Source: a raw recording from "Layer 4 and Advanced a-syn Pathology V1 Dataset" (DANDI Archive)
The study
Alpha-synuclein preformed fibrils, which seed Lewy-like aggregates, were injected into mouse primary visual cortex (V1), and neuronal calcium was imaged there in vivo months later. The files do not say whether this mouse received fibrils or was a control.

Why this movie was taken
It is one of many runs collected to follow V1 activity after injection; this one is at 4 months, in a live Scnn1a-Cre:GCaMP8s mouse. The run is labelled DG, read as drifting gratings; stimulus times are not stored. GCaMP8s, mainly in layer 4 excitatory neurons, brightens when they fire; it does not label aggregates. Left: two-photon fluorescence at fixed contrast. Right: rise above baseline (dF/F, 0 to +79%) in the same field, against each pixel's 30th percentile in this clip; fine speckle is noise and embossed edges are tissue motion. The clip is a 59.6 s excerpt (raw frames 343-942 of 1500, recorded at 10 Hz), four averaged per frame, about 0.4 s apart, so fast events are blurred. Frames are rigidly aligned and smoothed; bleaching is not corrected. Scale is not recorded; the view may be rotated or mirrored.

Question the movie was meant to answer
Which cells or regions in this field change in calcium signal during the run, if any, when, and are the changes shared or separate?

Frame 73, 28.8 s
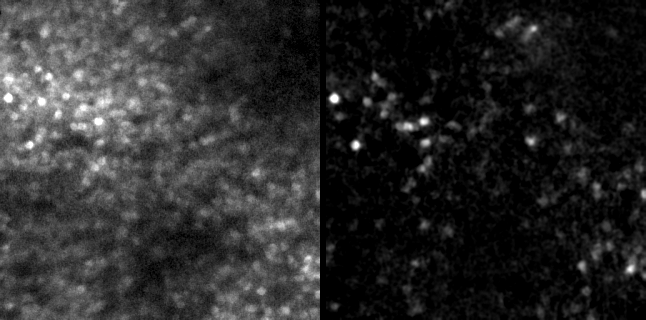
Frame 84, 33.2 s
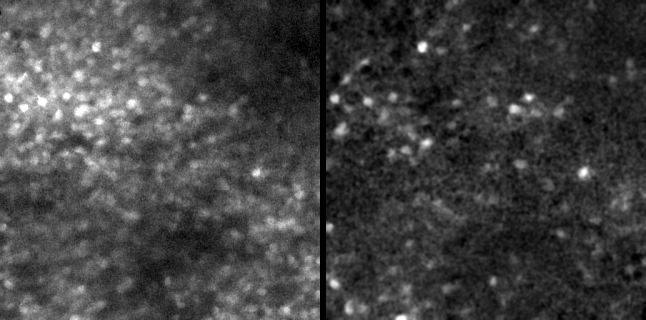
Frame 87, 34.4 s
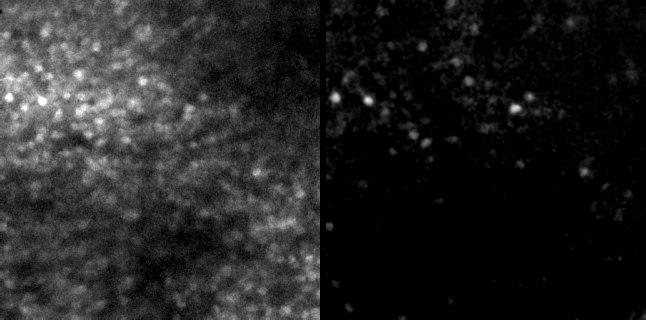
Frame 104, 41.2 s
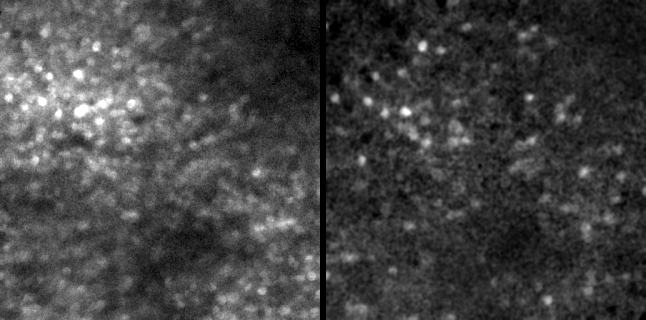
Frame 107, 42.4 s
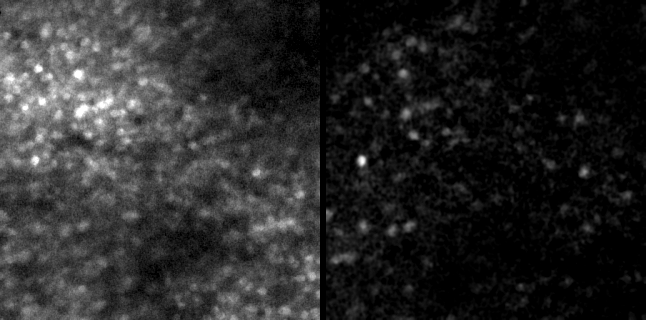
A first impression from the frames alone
A co-active trio stays raised for about 12 s across several shared troughs. Seen: at matching positions, all three neurons are raised in nearly every contact-sheet frame from 28.8 to 41.2 s. They remain as faint peaks around 32 s and at 38.8 s, when almost everything else is below baseline. They are weak or absent at 27.2 s and lost as a group by 42.4 s. The notes described this stretch mainly as turnover, so a slow ensemble epoch was missed. Known: GCaMP8s decays in well under a second, so a 12 s hold needs renewed spiking or another cause. Inference: this could be a sustained network or arousal state lasting about three 4 s cycles, with visual drive riding on top. The main rival is a slow depth shift, because the epoch begins near the tissue movement at 26.4-30 s. Elevated calcium without matching spikes is also possible but untested.

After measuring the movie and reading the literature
Three V1 cells stay bright about 15 seconds
In one recording from one mouse's visual cortex, three selected neurons brightened at about the same time and stayed bright for 15 to 17 seconds, but the cause was not tested and single cells with holds of 10 seconds or more also occur in four of five other recordings, one of them without visual stimulation.

The tests that would decide the cause cannot be run: the 10 Hz raw run, stimulus times, running, pupil and a depth stack are not available. What follows is a confirmed observation with an untested cause.

Seen: three scattered V1 cells brighten at 27-28 s and stay bright until 42-44 s, 15.6 to 17.2 s rather than 12 s. At three of three shared troughs each of the three lies above all nine troughs outside the epoch, whichever neuropil coefficient is used. B is the weakest case, because it is clipped in the left panel and its unclipped edge dips to about baseline near 32 s. Averaging and display cannot make a 15 s hold, but the excerpt covers only 60 of 150 s, so recurrence is unknown.

The trio is a selection made because the cells hold. A fourth cell holds from 28.0 to 42.0 s and two more join for part; 12 of 298 regions rise and 13 fall. Shared start and end beat chance in two of five settings. Within the epoch faster fluctuations are little related (r 0.01 to 0.37): a shared envelope, not shared beats.

Focus: onset coincides with image displacement. Changes in the field are broader than between the flanks (25 against 12 regions), and stable pixels match slightly less across both epoch edges, by about what a 0.3 pixel shift gives. Neighbours do not change together, and mean lateral position and contrast are steady. A large shift is excluded; a small reversible one is not.

Stimulus: a 4 s rhythm marks the grating movies and not the spontaneous one. Boundaries here are about 16 s apart, tempting one to read four repeats of one grating, but the other movies do not share that spacing.

Other movies: single-cell holds of at least 10 s occur in four of five, including the spontaneous run (20 of 276), with slow drift not excluded; 356 has none. A synchronous group of such holds beats chance in none of them, though two have larger groups at 6 s. The same cells could not be followed.

The most likely reading, at about 45%, is ordinary slow turnover of cortical state. Arousal is a guess: correlations with image jitter are weak. The nearest paper opened, PMC6458908, already describes infraslow, arousal-linked firing with opposing cells; what is left is one more example, in calcium. No source paper was found, injection status is unknown, and nothing here bears on synuclein.

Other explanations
1. Stimulus block, about 25%: the grating movies have a 4 s rhythm (3.98-4.02 s in 4 of 5; 4.12 s in 363), absent from the spontaneous one. Main-movie population boundaries at 45.9, 61.9, 78.3 s are 16.0 and 16.4 s apart, about four cycles, and a 16 s period segments this movie best of five tried. Against: other grating movies give 15.2/20.4, 10.8-12.8, 9.6-16.8 and 8.4-19.2 s, the spontaneous movie 10-14 s, by the same measure; A, B and C lock poorly to the cycle (inter-cycle r 0.05, -0.03, 0.20), though the fourth cell locks at 0.52. Stimulus order untested.
2. Small depth or lateral shift, about 20%: onset coincides with displacement; changes are broad (above); stable-pixel similarity is lower across both epoch edges (0.989, 0.987) than within flanks (0.992, 0.990) or across flanks (0.990), and stays lowest for epoch against post after excluding the 40% most changed pixels (0.986 against 0.989). Against: the size equals a 0.3 px shift (0.987), and 1 px gives 0.944; neighbours do not change together; mean lateral position is -0.02 px per axis; low-variance frame similarity is 0.876 within the epoch, 0.874 and 0.871 to the flanks, 0.876 between flanks; contrast of stable pixels is unchanged. A large shift is excluded, a small reversible one is not.
3. Chance overlap of long bouts in separate cells, about 7%: synchrony p is below 0.05 in only 2 of 5 settings.
4. Calcium held up without spikes, including pathology, about 3%: no evidence; the cells return to baseline and injection status is unknown.

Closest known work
Nearest: PMC6458908 (passages read). Single cortical neurons show infraslow rate changes largely determined by arousal; a substantial proportion fire against the population on slow but not fast timescales; 65% (350/541) coherent with pupil at 0.03 Hz. Same: slow timescale, raised and lowered cells, slow coupling differing from fast. Differs: electrophysiology, mainly prefrontal by its abstract, with pupil measured. Left as new: only that one such epoch is seen in calcium in a Scnn1a-Cre V1 field; no new principle.
PMC5030095 (passages read): in mouse V1 with gratings 47% of layer 2/3 excitatory cells were locomotion responsive, and layer 4 did not differ significantly; it has a running record, missing here.
PMC11015011 (passages read): V1 ensembles of co-active and inactivated cells in gratings; ensemble responses about 1.6 s in 2 s stimuli, layer 2/3.
PMC8376248 (passages read): V1 ensembles stable or transient over days.
PMC10060165 (passages read): jGCaMP8s kinetics.
PMC8643497 (one methods passage read): alpha-synuclein and cortical calcium in vivo; no held trio in that passage.

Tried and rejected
Ring-subtraction artefact: rejected, all three cells raised at troughs with coefficients 1, 0.7 and 0. Display clipping as the cause: rejected for A and C; it hides B's plateau shape. Large lateral or focus shift: rejected with blur and shift controls; a small one is kept as a rival. An earlier stable-pixel test (0.83-0.90 across the epoch edges against 0.92-0.94 between flanks) pointed to an epoch-specific image; it included changing cells, and the gap shrank but did not vanish under symmetrical exclusion. Universal 16 s stimulus block: suggested by this movie, not supported by the others. Same cells elsewhere: fields do not register. Could not be run: 10 Hz traces of all 1500 frames, spike inference, z-stack, running and pupil alignment. A check failed and a check stopped part-way on script errors; both were rerun.

